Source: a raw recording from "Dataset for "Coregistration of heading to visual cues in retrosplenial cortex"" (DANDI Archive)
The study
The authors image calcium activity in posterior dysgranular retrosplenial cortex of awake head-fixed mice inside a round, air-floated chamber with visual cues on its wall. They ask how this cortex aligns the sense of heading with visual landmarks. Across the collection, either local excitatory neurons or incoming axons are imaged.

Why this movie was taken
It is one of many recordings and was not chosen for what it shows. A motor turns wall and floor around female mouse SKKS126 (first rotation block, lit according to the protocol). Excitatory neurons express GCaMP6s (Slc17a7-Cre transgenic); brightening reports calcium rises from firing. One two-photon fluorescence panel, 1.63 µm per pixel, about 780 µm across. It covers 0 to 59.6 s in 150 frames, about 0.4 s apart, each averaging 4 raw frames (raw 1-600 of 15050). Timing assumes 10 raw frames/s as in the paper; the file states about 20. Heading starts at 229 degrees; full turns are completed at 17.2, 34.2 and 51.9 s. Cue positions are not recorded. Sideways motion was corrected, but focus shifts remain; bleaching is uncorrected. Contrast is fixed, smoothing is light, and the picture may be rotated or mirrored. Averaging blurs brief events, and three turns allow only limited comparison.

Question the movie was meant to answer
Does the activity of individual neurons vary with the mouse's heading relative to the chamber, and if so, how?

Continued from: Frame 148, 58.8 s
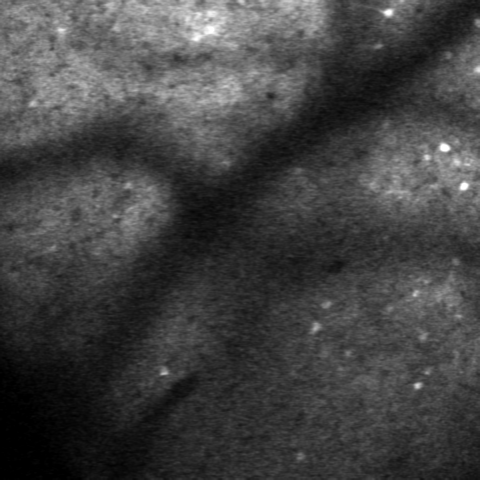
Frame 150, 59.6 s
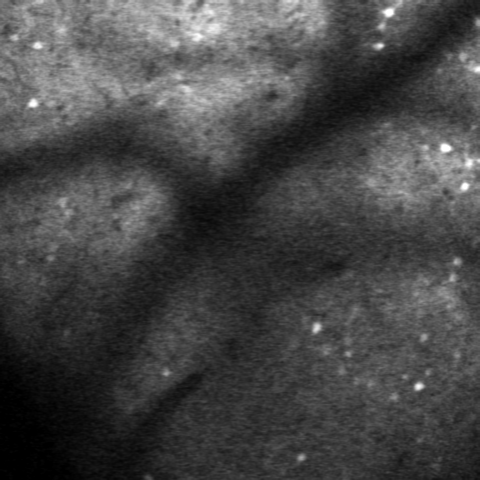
The cortex is probably moving in depth again, mostly between 59.2 and 59.6 s. Two somata in the lower tissue and one near the edge above the left vessel branch fade by 59.2 s, and the image blurs as if the brain moved during averaging. By 59.6 s two bright somata stand near that edge, a pair appears below the branch, and a soma with a nearby process strengthens above the right arm. Thin dark lines, probably capillaries, also emerge above the left branch, which calcium cannot explain.

One of the edge somata had only dimmed, having been bright at 57–58 s, and its return as the surroundings sharpen points to focus more than to new firing. Two somata beyond the fork persist.

At about 160 degrees into the fourth turn, the movie ends without a neuron shown to respond at one heading on every turn. The nearest case, beyond the fork, was lit at overlapping headings on the first two turns and was not seen on the third, when even its close neighbour was dim. That does not mean these cells lack tuning: depth motion hides too many of them, and three turns are too few.

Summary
Retrosplenial excitatory neurons are thought to combine heading signals from the thalamus with visual input. GCaMP6s brightens as firing raises their calcium, then loses half its signal over roughly 0.4 to 2 s (PMC4177405). From 0 to 59.6 s a minority of somata stood bright above the neuropil, while the brain repeatedly moved in depth under the objective, probably because the mouse ran, braced or shifted. The texture of the unlabelled tissue changed in step, most sharply at about 3.2, 4.4, 17.2–17.6, 20.0, 29.2, 44.4 and 52.4 s. A few planes were visited again and again, so many cells came and went together. Losses at 44.4 s were too fast for calcium clearance.

Within nearly unchanged planes, a few cells beyond the vessel fork probably did change their firing. One fired at 24.8–28.8 s and, about half as brightly, at 8.8–12.4 s. An elongated soma was bright at about 7–20, 29.6–35 and 38–43 s. A third, bright almost throughout, dipped to 40% at 31–33.2 s and recovered within a second. A fourth fired at 44.8–54 s only.

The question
This movie does not answer the question. No neuron was shown to brighten at the same heading on every turn. The best candidate was lit about 185–265 degrees into the first turn and 165–250 into the second. It was not seen on the third, but its neighbour 15 µm away was also dim then, so depth may have hidden it. Other active cells fit poorly with one narrow heading: the elongated soma stayed bright across most of the first turn, and the 44.8–54 s cell was dark at those headings before. Of 129 intermittently bright somata, 8 repeated their heading profile across the three turns at the 5% level, where about 6 are expected by chance. The same comparison finds a cell peaking within 20 degrees on all three turns in another mouse whose plane stayed steady. Simulated tuned cells are found 97% of the time when always visible, but only about a third when hidden half the time, as many are here. Absence of evidence is therefore not absence of tuning.

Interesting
1. The cell lit at overlapping headings on two turns is the one worth following. Confidence that it fired is moderate, that it is tuned low. Track it over the full recording, using only frames at its depth, and in darkness.

2. The continuously bright soma pauses for about 2.5 s at 31–33.2 s while close neighbours hold and another flashes beside it. This could reflect local inhibition, or unrelated firing. Confidence that it is calcium is moderate, because the plane was steady; the cause is unknown. It did not pause at that phase of the first or third turn. Test for recurrence and for its relation to running or pupil size.

3. Around 40 and 44.8 s the neuropil brightens across the whole field by about a tenth to a fifth, as many somata appear. Shared arousal or movement could drive it, but the vessel shadow brightens too, so depth or stray light may contribute. Confidence is low. Test with a calcium-insensitive marker and running records. The depth steps show no locking to heading in these turns.

